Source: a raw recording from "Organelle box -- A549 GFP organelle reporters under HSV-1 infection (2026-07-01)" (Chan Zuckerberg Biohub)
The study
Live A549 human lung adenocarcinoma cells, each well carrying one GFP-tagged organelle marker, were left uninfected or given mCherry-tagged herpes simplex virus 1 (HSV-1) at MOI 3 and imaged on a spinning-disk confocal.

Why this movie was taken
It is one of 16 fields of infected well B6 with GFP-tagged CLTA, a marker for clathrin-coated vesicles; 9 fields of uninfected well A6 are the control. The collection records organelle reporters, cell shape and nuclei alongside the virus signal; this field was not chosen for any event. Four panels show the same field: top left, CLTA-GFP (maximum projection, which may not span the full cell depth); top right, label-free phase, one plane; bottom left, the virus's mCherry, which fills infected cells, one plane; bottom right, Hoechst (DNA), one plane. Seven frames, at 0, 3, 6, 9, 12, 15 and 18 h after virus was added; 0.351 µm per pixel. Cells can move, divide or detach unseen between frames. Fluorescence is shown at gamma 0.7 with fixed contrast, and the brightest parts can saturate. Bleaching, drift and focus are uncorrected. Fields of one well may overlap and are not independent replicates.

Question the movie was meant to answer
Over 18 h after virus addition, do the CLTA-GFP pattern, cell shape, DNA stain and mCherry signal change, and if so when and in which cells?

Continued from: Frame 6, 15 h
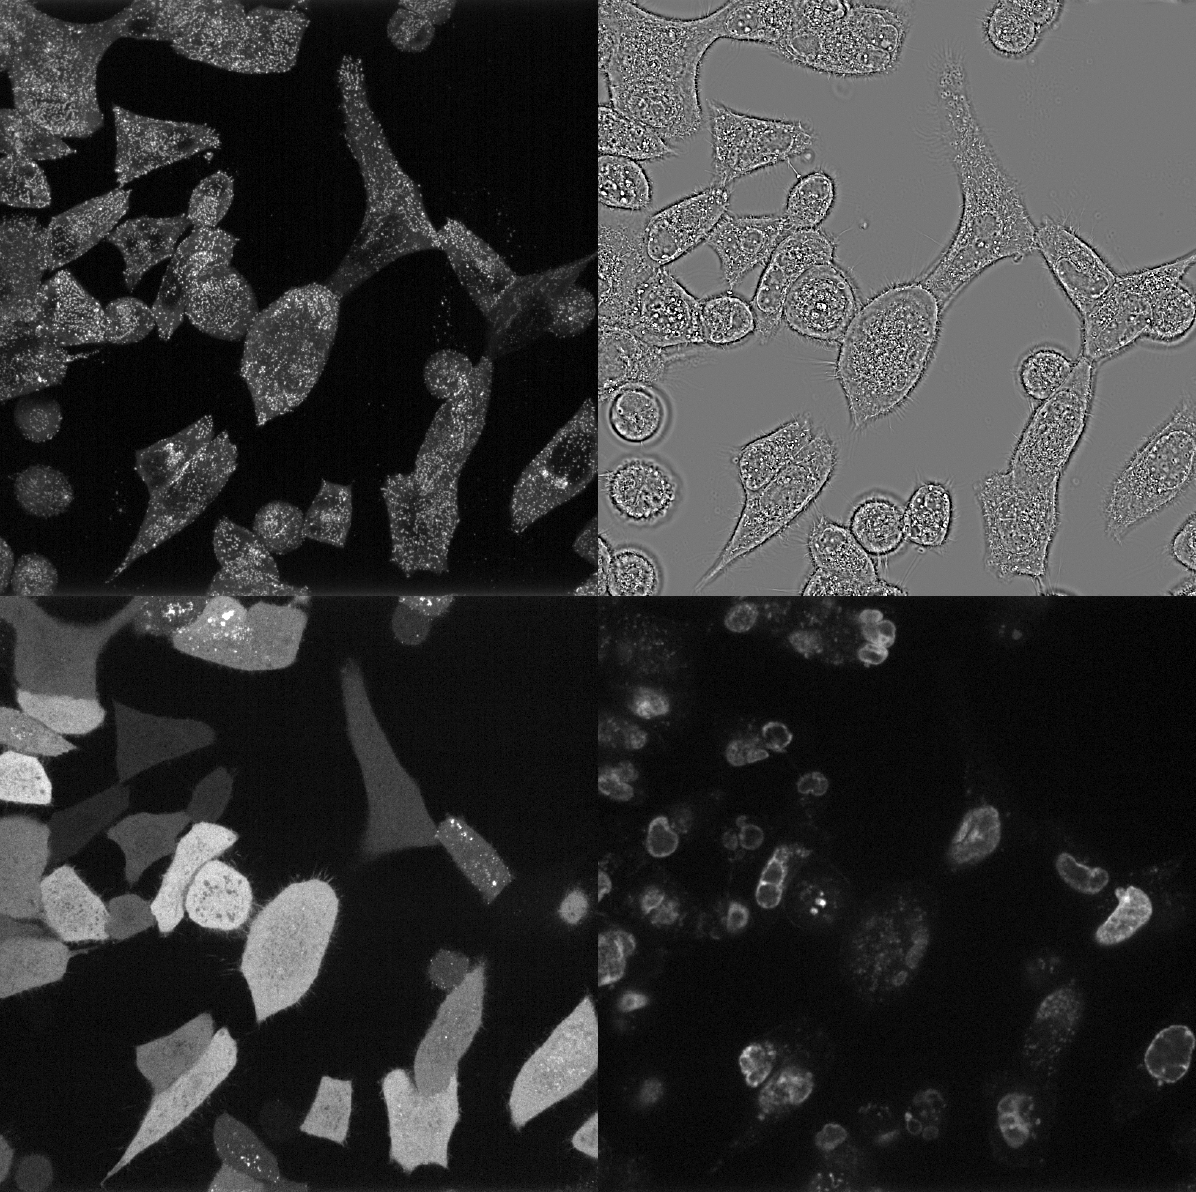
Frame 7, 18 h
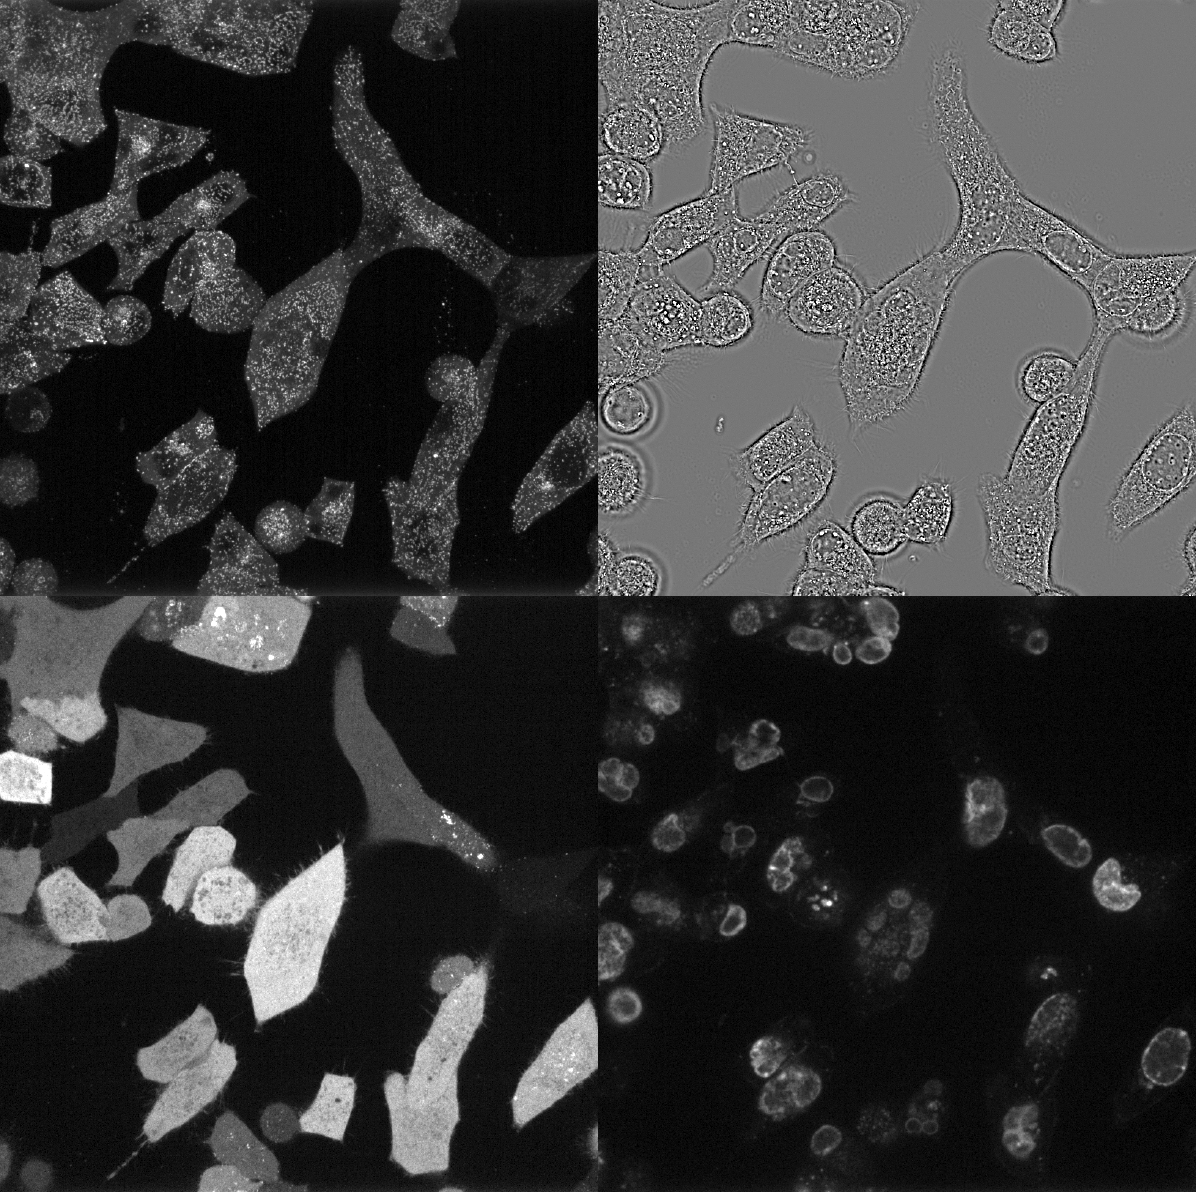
Fusion between infected neighbours now looks likely in the right-hand group. At 15 h the retracted upper cell and the punctate wedge-shaped cell met at a sharp border, the wedge about 1.5 times brighter; diffuse mCherry now runs almost evenly through one continuous outline, while two nuclei remain and the bright bodies stay mostly at the wedge end. HSV-1 glycoproteins can drive such fusion, though it is rare in most HSV-1 infections (PMC5962101).

Converging brightness is not enough by itself. The lower-left pair now matches closely yet keeps a visible border, as expected if both simply keep expressing. The long right-hand strip's upper cell has overtaken the lower one, and the centre-left pair still shows a step, so neither demonstrates fusion.

Beside the bean-shaped-nucleus cell, the small bright mCherry patch is gone, although phase still outlines a rounded cell there. A faint haze, about twice the nearby background, fills the bean-nucleus cell, perhaps reporter diluted by fusion, or its own late expression with the round cell lifted out of plane.

Expression still rises in many cells. The large central cell shows at least five separate nuclear bodies around a speckled centre, consistent with a multinucleate or micronucleated cell. Rim-bounded nuclei are more widespread, consistent with late remodelling. The lower-left spindle cell has shortened, leaving a beaded trail. CLTA puncta and some juxtanuclear foci survive, so late infection has not abolished clathrin coats; a few round cells remain reporter-dim.

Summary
HSV-1 turns A549 cells into virus-producing cells by expressing its genes from the nucleus while it draws on host membranes and loosens adhesion. At 0–3 h the cells were mostly spread, running clathrin traffic as scattered CLTA puncta and juxtanuclear clusters, with no detectable reporter. By 6 h the sheet had retracted into spindle-shaped and rounded cells; one cell clearly expressed mCherry and a few were barely detectable. Expression was clear in about a dozen more cells by 9 h, then rose and spread unevenly to 18 h, probably reflecting different genome doses or start times. Host DNA moved to the rim of some nuclei from 9 h and of many by 15–18 h, consistent with growing replication compartments. Some rounding was mitotic: two rounded cells gave pairs that stayed joined by fine bridges and DNA threads for hours and later expressed mCherry. Clathrin coats persisted, while juxtanuclear foci dispersed in some cells and returned in at least one by 12 h. Between 12 and 18 h a few neighbours lost their mCherry borders, suggesting fusion.

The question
Largely answered for timing, less for cause. Shape changes first: cell-covered area fell from 81% at 3 h to 56% at 6 h and 41% at 9 h, before most cells show clear mCherry. Three uninfected fields instead spread from 70–79% to 81–94% over 3–9 h, and another infected field retracted too, so retraction accompanies infection rather than imaging. The mCherry signal is clear in one cell at 6 h, in many by 9 h and in most by 15–18 h; a few round cells remain dim, and controls stay empty. DNA becomes rim-bounded in lower spindle cells at 9 h and more widely at 15–18 h, mainly in expressing cells; the controls viewed through 18 h showed no comparable change. CLTA-GFP changes least: its mean level barely moves, but CLTA-rich foci fall from about 40 at 3 h to 23 at 18 h, while in controls they rise from 27–29 to 33–45. Cell rounding and thickness can contribute, so a direct viral effect on clathrin is not shown.

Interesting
1. Between 15 and 18 h the retracted upper cell and its wedge-shaped neighbour lost their sharp mCherry border, yet the bright bodies stayed mostly at one end. Fusion that mixes cytosol but not organelles or aggregates could do this; two upper-edge mergers at 12–15 h may be similar. Moderately sure, because the lower-left pair reached equal brightness while keeping its border. Test with frequent imaging, differently labelled cells, photobleaching across the junction and a fusion-deficient gB or gH virus.

2. Retraction preceded detectable mCherry in several cells and did not occur in uninfected fields. Early viral proteins may weaken adhesion before the reporter accumulates, or the inoculum may act without gene expression. The order is clear, the cause is not; compare UV-inactivated virus, and immediate-early protein and focal-adhesion staining.

3. The cell with the intensely stained, bean-shaped nucleus stayed nearly mCherry-dark to 15 h and gained only haze at 18 h. Its chromatin or physiology may resist infection, or it may simply have escaped it; its changing outline may only be tilt. This is one cell, so low confidence; sort cells by DNA content and Hoechst intensity, then measure viral genomes and ICP4.

